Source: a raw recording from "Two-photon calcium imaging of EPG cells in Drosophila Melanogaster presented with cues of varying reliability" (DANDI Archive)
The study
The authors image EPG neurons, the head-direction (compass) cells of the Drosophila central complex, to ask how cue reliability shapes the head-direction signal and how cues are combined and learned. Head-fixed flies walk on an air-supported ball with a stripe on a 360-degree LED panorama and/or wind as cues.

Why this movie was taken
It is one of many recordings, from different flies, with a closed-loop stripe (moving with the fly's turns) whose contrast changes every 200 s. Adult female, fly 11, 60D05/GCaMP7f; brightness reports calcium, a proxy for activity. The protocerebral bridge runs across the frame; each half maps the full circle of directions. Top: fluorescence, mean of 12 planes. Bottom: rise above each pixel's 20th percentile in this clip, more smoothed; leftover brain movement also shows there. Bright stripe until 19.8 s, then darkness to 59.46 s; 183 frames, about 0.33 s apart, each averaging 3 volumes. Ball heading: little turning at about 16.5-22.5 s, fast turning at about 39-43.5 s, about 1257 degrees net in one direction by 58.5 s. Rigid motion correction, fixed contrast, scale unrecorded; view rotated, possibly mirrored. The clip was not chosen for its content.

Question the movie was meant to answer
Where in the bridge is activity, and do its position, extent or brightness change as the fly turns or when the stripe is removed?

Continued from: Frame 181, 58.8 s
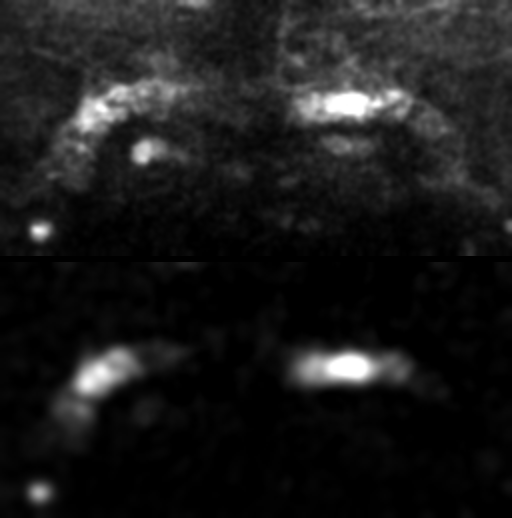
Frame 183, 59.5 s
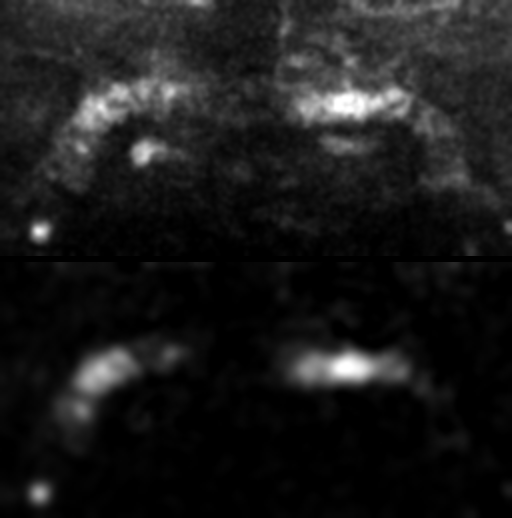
The EPG bump almost stops and weakens at the end of the clip, still in darkness. Both bridge copies dim together from 58.8 to 59.5 s while their main peaks stay in nearly the same glomeruli. The leading flank strengthens slightly toward the midline in one half and the peak there evens out up the shoulder, but the other copy shows no lasting shift, so any advance is only a fraction of a glomerulus. Falling locomotor drive is the likeliest cause, with PEN input no longer pushing the ring hard, though the heading record ends at 58.5 s. The neurite below the arch dims a little too, so slight tissue movement may contribute.

Over this clip, removing the stripe neither abolished the bump nor clearly weakened or widened it in a lasting way. Its brightness and width varied more with bump movement and position. Recurrent connections probably maintain the signal, but its position did not keep pace with the fly: about 800° of bump travel against 1257° of net ball rotation. One fly and one cue change cannot show whether the stripe would have prevented that error.

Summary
EPG neurons repeat the compass map in both bridge halves, so one ellipsoid-body bump appears twice. Recurrent excitation and broad inhibition probably keep it compact, while PEN self-motion input shifts it.

Under the bright stripe the copies rocked back and forth together, advanced by two to three glomeruli at 11-16 s, then dimmed from 17.0 to 19.6 s as the fly turned little. The bump survived darkness at 19.8 s and was bright again by 22.2 s. It went back by a glomerulus at 24-25 s, swung forward at 25-26 s, and crossed the wrap point at about 33-34 s, with four patches replacing two. It left the wrap in the same direction by 39.2 s, one lap from the start. During fast turning it advanced about five glomeruli between 40.2 and 44.4 s, then slowed and weakened. It reached the wrap point again at 47.7 s, crossed the same way at 53.3 s and re-formed by 57.2 s. It ended two laps and one to two glomeruli beyond its starting position, still localised.

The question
The movie answers this partly. Activity forms one matched pair of patches, usually two to four glomeruli wide, that can occupy any part of the map; near the wrap point they split between the ends of each half (34.0, 53.3 s). Position changes with turning: the bump follows slow turns closely at times (14-16, 36-39, 45-48 s), but covers only about a third of fast ones in darkness (39-43.5, 57-58.5 s), and sometimes moves with almost no net turn (11-13, 21-25 s). Extent broadens briefly in fast shifts (43.1-44.4 s) and in a weak transition at 37.2 s. Brightness tends to rise with movement, but also varies with position. Removing the stripe caused no lasting loss or widening (19.6-22.9, 59.5 s); dimming began beforehand, and at matched positions the bump was usually at least as bright in darkness. Two other flies did dim during darkness, without matching for movement or position, so a cue effect on amplitude is not excluded.

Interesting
1. The bump moved roughly 800° net, against the ball's 1257°. The two agreed at 39 s (about 375° each); the gap opened in fast turns. EPG neurons may under-integrate fast self-motion in darkness, as a saturating PEN circuit would (PMC5440168). By 45 s the gap was close to one whole lap, so a missed lap must be considered. Yet the gap grew gradually, no step between frames exceeded about 50°, and the 57-58.5 s turn fell short by only 107°. Confidence is fairly high for the shortfall, moderate for the cause. Regressing bump speed on ball speed, in stripe and darkness, at the full volume rate would test this.

2. Far-lateral spots below the arch are heading-tuned: each is brightest when the lateral arm on its own side is active, at the same bump positions on successive laps (5-9, 40.5, 57.5 s for one; 22-32, 44.4 s for the other). They are probably EPG somata. Confidence is fairly high for the tuning, since nearby neurites stay steady, and lower for cell identity. One spot fades more slowly after the fast turn than before. Single-plane tuning curves and anatomical tracing would help.

3. The bump often slips back before advancing (39.9, 46.1, 56.5 s). The 46.1 s slip accompanies a small ball counter-turn, but the other two occur at the same map position one lap apart, without a net counter-turn. A ring with preferred positions that resists movement could do this. Confidence is high for the slips, low for the cause with so few cases. Aligning slips to ball velocity over many laps would separate these.

